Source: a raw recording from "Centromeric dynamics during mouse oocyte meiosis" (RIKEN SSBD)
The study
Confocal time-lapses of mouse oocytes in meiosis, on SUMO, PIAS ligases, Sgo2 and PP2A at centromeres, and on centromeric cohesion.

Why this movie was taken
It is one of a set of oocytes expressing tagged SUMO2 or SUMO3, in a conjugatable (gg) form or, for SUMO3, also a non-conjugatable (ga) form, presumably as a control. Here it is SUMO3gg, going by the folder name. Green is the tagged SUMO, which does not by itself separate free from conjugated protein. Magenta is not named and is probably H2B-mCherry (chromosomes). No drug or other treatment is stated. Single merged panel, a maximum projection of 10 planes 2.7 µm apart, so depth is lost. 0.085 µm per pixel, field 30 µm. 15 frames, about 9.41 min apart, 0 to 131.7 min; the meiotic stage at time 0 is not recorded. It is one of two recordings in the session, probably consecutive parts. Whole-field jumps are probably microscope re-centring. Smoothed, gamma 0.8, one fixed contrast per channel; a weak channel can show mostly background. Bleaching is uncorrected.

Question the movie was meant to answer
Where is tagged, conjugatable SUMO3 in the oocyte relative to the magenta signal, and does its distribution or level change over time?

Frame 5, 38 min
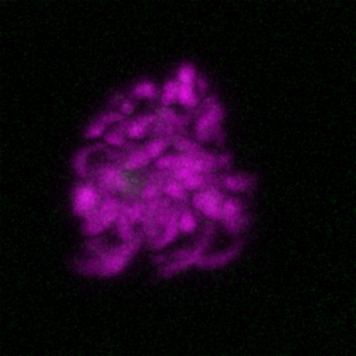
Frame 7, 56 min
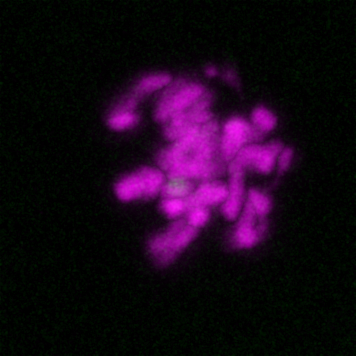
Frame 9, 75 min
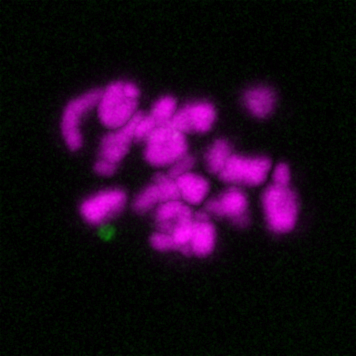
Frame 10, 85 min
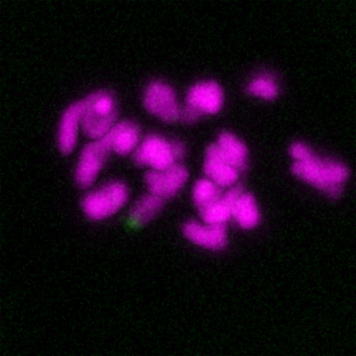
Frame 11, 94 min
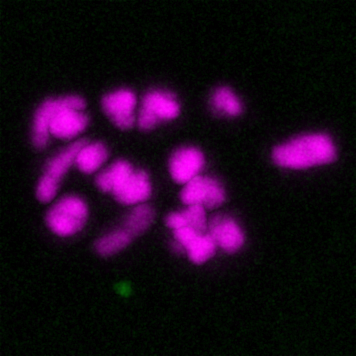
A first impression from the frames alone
A SUMO3 remnant is sorted out of the chromosome mass and moves away while shrinking. Seen: a diffuse patch about 3 µm wide at 28 min becomes a compact spot, reaches the edge of the chromosomes at 66 min, and is chromatin-free and several micrometres away from 94 min, ending as a trace at the field edge. Its movement is mostly outward and differs from that of its neighbours. Inference: the body is probably a nucleolar remnant that first condenses and is then excluded by the growing microtubule mass or carried by cytoplasmic flow or motors. Its compaction and brightening between 38 and 66 min, before the decline, suggests coalescence rather than passive dilution. What keeps SUMO3 there while the rest disperses is unexplained.

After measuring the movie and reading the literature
A SUMO droplet outlasts the egg's dissolving nucleus
In all four mouse eggs carrying attachable SUMO that were examined, one SUMO droplet, probably left from the nucleolus, outlasts the breakdown of the nucleus; it shrinks, and in two of the four it was seen clear of the chromosomes, while the single control egg kept no such droplet.

No nucleolar marker, tubulin label or SUMO inhibitor exists in this dataset, and only one non-conjugatable oocyte was examined. What the body is, what keeps it and what moves it are therefore inferences; its existence, shrinkage and displacement are seen.

The nucleus of this oocyte breaks down between 19 and 28 min. Afterwards one green body stands out. It narrows from 2.55 to 0.85 µm, lies 2.6-4.1 µm clear of chromatin from 94 min, and fades. Chromosomes also spread, so its radius was ranked among all chromatin pixels: it rises from the 5th percentile at 47 min to the 100th. The claimed brightening from 38 to 66 min is slight and never regains the 28 min signal, so it does not show coalescence.

All four conjugatable oocytes, three SUMO3gg and one SUMO2gg, keep one such body. It moves outward beyond general spreading in three; in the SUMO2gg oocyte it does not. It is clear of the chromosomes in two. The continuation of L16 shows it fading out about an hour later.

Two sister movies suggest the origin. Their first frame after breakdown shows a SUMO-filled disc of about 10 µm fitting the chromatin-rimmed nucleolus; later one spot is left. The spot holds only about 15% of the disc signal, so this is mostly loss with a retained remainder. A different nuclear body emerging in the 9.4 min gap is possible.

In the one non-conjugatable oocyte a nucleolar patch shrinks for one frame to about half of the disc brightness, and then nothing exceeds the cytoplasmic granules. Conjugatable bodies stay at 1.7-4.6 times their own disc. Forming a patch does not need conjugation; persistence may. With one control, its own contrast and a granular cytoplasm, this is a lead only.

Projection makes 'inside the chromosomes' uncertain and coarse z-spacing makes brightness dip, but neither yields a lateral gap. Microtubule exclusion, flow and motors cannot be told apart.

The source paper was not found and the record is silent. The nearest work places SUMO in the oocyte nucleolus, with artificial PML bodies persisting after breakdown and a karyosphere that disintegrates gradually. What appears new, in the passages read, is one SUMO body outlasting the nucleus and, in two of four oocytes, leaving the chromosomes.

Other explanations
(a) A pre-existing SUMO nuclear body persists, not the nucleolus; about 20%. For: bright SUMO bodies exist in the GV, including one over the nucleolus in L17 frames 3-4 and a body of about 4 µm in L20 frames 1-5. Against: in main and L20 they are gone one frame before breakdown; endogenous PML bodies are reported absent from mouse oocytes.
(b) Pericentric heterochromatin cluster; under 5%: the body is chromatin-free and leaves the chromosomes in 2 of 4. A second L17 spot at frame 6, on bright H2B, does fit this and is a different object.
(c) MTOC or spindle-pole structure; about 5%; association not excluded without tubulin or pericentrin.
(d) Aggregate of overexpressed conjugatable SUMO; about 20%, overlapping the main reading. My earlier counter-argument (ga equally bright yet not retained) is withdrawn: contrast is set per movie, so expression cannot be compared.
(e) ga difference due to oocyte-to-oocyte or expression differences, not conjugation; about 40%: one ga oocyte, with granular cytoplasm and higher background.
(f) Projection, focus or bleaching. Projection can overlay body and chromatin, so 'inside' is uncertain, but it cannot create a lateral gap; sparse z can produce the brightness dips (frame 13). Bleaching or focus may contribute to fading, not to narrowing and displacement.
(g) Chromosome spreading alone: excluded for 3 of 4 by radial rank; sufficient for L20. Microtubule exclusion, flow and motors: untested.

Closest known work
PMC9194678 (opened, passages), nearest: SUMO and PML clients co-localise in the nucleolus and pericentromeric heterochromatin of maturing oocytes; after resumption PML with SUMO gathers round chromosomes. Same: SUMO in the oocyte nucleolus. Left as new: a single SUMO body that outlasts breakdown and can leave the chromosomes; not in the passages read.
PMC11354524 (opened, passages): artificially assembled PML bodies persist in cytoplasm away from DNA after GVBD. Same: a nuclear condensate outlives the nucleus. Differs: artificial, several, long-lived.
PMC11503394 (opened, passages): the karyosphere disintegrates gradually at GVBD but stays recognisable for a time. Same: a transient remnant. Differs: no SUMO, no outward move.
PMC8082495 (opened, passages): FBL-GFP in live GV oocytes; no follow-through past GVBD in the passages read.
PMC4616058 (opened, passages): SENP3 and SUMO-2/3 conjugates; no remnant in the passages read.
PMC6138424 (abstract only): SUMO-dependent rings on worm oocyte chromosomes; differs.

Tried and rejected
Brightening as coalescence in the main movie: rejected (integral at 66 min below that at 28 min with gamma undone). 'The whole nucleolus condenses into the spot': rejected, about 85% of the disc signal is lost. 'All four move to the edge': narrowed to 3 of 4 by radial rank. 'ga nucleolus holds at least as much SUMO': withdrawn, movies are contrast-scaled separately. Origin from the two bright GV bodies of main frames 1-2: not supported, gone at frame 3. Tracking in 1_L16 after frame 9: rejected, the maximum jumps to field corners. Tracker hits on the wrong focus: L17 frames 5-6 (a chromocentre; frame 6 position set by hand), L16 frames 7-8, L20 frame 7 in a check. Positive control for the ga null: the same filter finds gg bodies at SNR 10-75; in ga the in-chromatin maximum goes 12 (frame 5) to 4-5. The 1_L16/2_L16 join is by eye from chromosome layout.

